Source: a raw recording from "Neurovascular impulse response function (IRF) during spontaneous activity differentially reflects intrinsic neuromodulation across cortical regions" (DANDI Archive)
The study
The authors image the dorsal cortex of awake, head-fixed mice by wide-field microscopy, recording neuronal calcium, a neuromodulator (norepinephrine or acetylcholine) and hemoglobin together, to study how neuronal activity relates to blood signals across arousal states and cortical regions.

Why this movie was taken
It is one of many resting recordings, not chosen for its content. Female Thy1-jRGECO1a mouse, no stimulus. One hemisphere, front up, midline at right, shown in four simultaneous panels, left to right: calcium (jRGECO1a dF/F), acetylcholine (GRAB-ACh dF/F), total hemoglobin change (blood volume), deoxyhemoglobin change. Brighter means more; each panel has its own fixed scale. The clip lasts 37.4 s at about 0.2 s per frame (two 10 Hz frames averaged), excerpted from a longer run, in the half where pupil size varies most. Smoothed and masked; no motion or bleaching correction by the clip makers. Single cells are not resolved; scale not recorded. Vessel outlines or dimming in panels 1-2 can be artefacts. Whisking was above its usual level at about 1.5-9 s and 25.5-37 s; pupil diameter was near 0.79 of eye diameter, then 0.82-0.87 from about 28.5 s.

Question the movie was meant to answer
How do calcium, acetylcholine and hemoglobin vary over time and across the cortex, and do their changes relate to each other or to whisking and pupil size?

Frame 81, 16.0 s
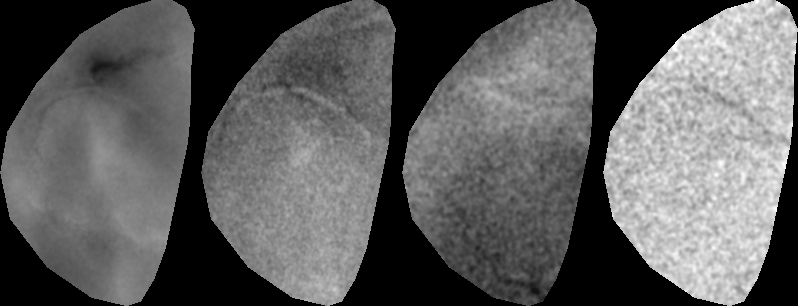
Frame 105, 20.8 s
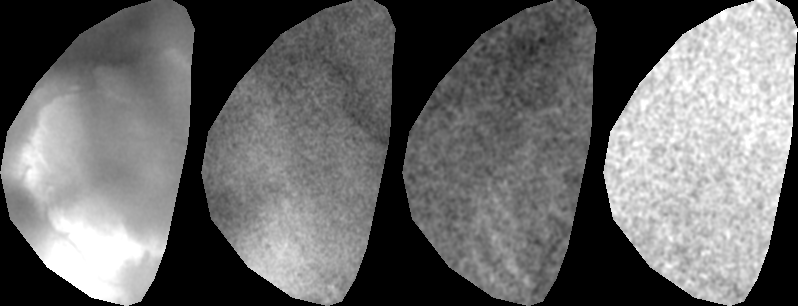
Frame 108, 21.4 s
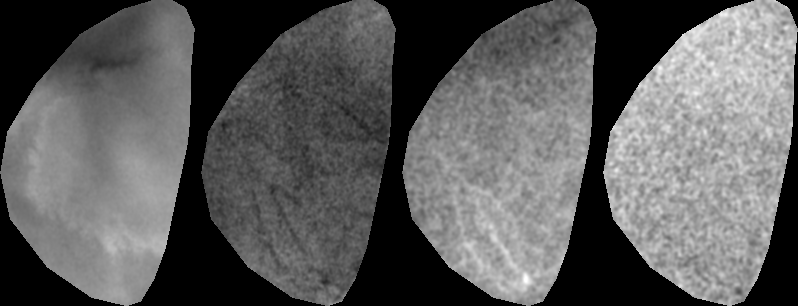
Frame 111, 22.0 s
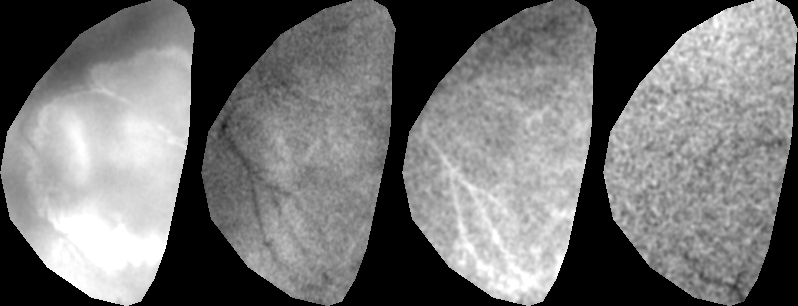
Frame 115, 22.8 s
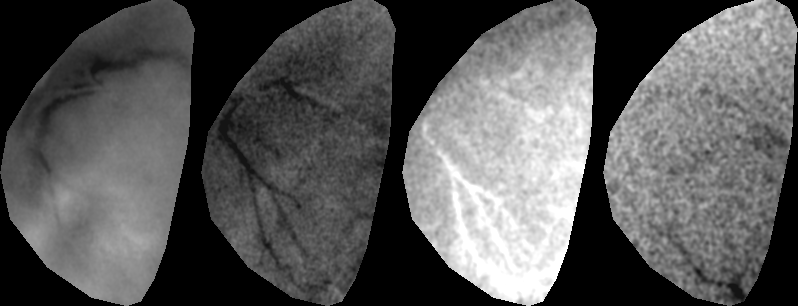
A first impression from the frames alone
A growing train of posterior bursts, roughly 1.2 s apart, in an awake mouse with a wide pupil. Seen, with my notes: activity peaks near 16.8 (lateral and central), 18.0, 19, 20.2-20.8, 22.0 and 23.2-23.4 s, separated by brief widespread silences; the posterior bursts grow to 20.8-22.0 s, then wane, and the train ends shortly before whisking returns. Established: slow alternation of shared firing and silence belongs mainly to low arousal or sleep, and a wide pupil usually accompanies desynchronised cortex. Inference: cortex may enter a slow-oscillation-like mode that pupil size misses, with each cycle recruiting more tissue until it stops. A wide pupil could reflect dim light instead of arousal, and abnormal bursts occur in some indicator-expressing mouse lines, so both need excluding.

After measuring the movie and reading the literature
Bursts in back cortex, with no proven rhythm
In one of six short recordings, the back of an awake mouse's cortex flared and dimmed several times in about six seconds while its pupil stayed wide and its whiskers were nearly still, but the flares were not measurably rhythmic and their cause is untested.

The tests that would decide this could not be run: there is no electrical recording, body-movement trace, light level or full-length run. What follows is one six-second bout in one of six movies.

Between about 18 and 23.5 s the posterior cortex produces several strong calcium bursts. Three have prominence above 4% dF/F, reaching 7-11%, and cortex above 3% grows from 13% to 84% before the train fades. No comparable train appears in 5 of 5 other movies. The slow-band amplitude is twice their maximum, but only about 1.3 times once each movie is scaled to its own fluctuation. Bursts differ between regions and blood volume follows by 1.2 s, so they are probably neuronal.

The rhythm is not shown. Seven intervals range from 0.6 to 1.2 s, and power near 0.8 Hz does not exceed autocorrelated noise (p=0.26-0.28). The test would catch a rhythm carrying half the variance 92% of the time, but one carrying a quarter only 36%. Intervals in the train are less variable than before it, a point for the reader, but few. Averaging matters: the clip already averages two 10 Hz frames, faster activity would alias, and further averaging merges peaks towards longer spacing. Display clipping flattens the two largest peaks. The dips between the largest bursts stay above baseline; the fullest quiet comes after the train.

My preferred reading, ordinary synchronised activity in near-still wakefulness, is an inference at about even odds. Most bursts fall at floor whisking, and frontal fluctuation falls with whisking in this mouse. But the posterior relation is weak and not significant, the last two bursts lie in a bin slightly above floor, and the three other mice with traces show no such relation. Tight front-to-back coupling is not special to the train. The raw acetylcholine signal is low across the cortex, yet it mirrors blood volume, and after correction posterior acetylcholine is not low.

A sleep-like mode, an unrecorded sound or movement, and interictal-like events all remain possible. For the last, some peaks are as narrow as sampling allows, although the largest are broader, graded and posterior.

The nearest paper opened, PMC7758730, already shows that low-frequency widefield synchrony in awake mice is only partly explained by pupil size. What is left as new is a single striking example. The source paper was not found; its record mentions nothing similar. Full 10 Hz runs with movement traces would show whether such trains recur.

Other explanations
1. Slow-oscillation-like mode that pupil misses (the reader's), about 15%. For: growing recruitment, partial alternation, flat wide pupil, lower interval CV. Against: no detectable rhythm, incomplete dips, one 6 s bout, corrected posterior acetylcholine not low. Needed test, electrical recording, not possible. Pupil: the group's earlier rig shields light from the eye (PMC11177117), so a wide pupil could mean darkness; light level here is unknown. The pupil still rose to 0.87 later, so it was not at ceiling.
2. Unrecorded sensory event or body movement driving posterior cortex, about 20%. For: posterior focus, other large single posterior peaks, the strongest bin is above whisking floor. Against: none measured; the movement trace was not supplied, so untested.
3. Interictal-like events from indicator expression, about 8%. For: about 10% dF/F, roughly 1 s spacing, and several peaks only 0.19-0.24 s wide, at the sampling limit (18.0, 20.2, 22.6 s). Against: the three largest are 0.47-0.79 s wide, amplitudes and maps vary, focus is posterior whereas GCaMP6-line events are mostly antero-lateral; 0/2 in Thy1-GCaMP6s GP4.3, a different line and few mice. Not excluded.
4. Lamp, motion, hemodynamic or processing artefact as the whole cause, about 4%. Against: regional pattern, HbT lags calcium. Averaging does affect the timing (see observation).
Remaining about 3%: none of these.

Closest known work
Nearest, opened in passages: PMC7758730, Jacobs et al. 2020. Same: awake-mouse widefield calcium low-frequency power, higher with small pupil and disengagement, and not fully explained by pupil. Different: 3-6 Hz, task, many trials; here irregular bursts with 0.6-1.2 s gaps at rest, one bout. Left as new: only this one example of a growing, posterior-strongest train under a flat wide pupil.
PMC12873260 (opened, passages): 5-MeO-DMT gives slow waves with OFF periods and wide pupils in awake mice. Same: slow waves with wide pupil. Different: drug, and electrical proof.
PMC5604087 (opened, passages): epileptiform events in GCaMP6 lines; differs in line, site and stereotypy.
PMC6181368 (opened, keyword passages): Thy1-jRGECO1a lines; the keyword search found only a remark on viral overexpression.
PMC11177117 (opened, passages): imaging method.
Not opened, search abstracts only: PMC4699003 and PMC6476345, synchronised states in quiet waking; PMC12894671, 5 Hz bouts in visual and retrosplenial cortex, too fast for this movie.

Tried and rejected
Rhythm near 0.8 Hz: spectrum, AR(1) surrogates, phase-locking, six peak thresholds; not detected, with limited power. Whisking suppressing fast posterior fluctuation: not significant in either clip of this mouse by circular shift. Front-posterior coupling as a special mark of the train: matched or exceeded in 3 of 5 other movies. Low acetylcholine as explanation of posterior power: absent raw (rho -0.09) and after HbT regression (0.05); front and middle relations shrink from -0.60 and -0.64 to -0.45 and -0.35, and in the other run the regressed ones are not significant. Repeated-frame, lamp and vessel-shading artefacts: no support. Not possible: EEG/LFP, body movement, light level, raw 10 Hz data, full run.

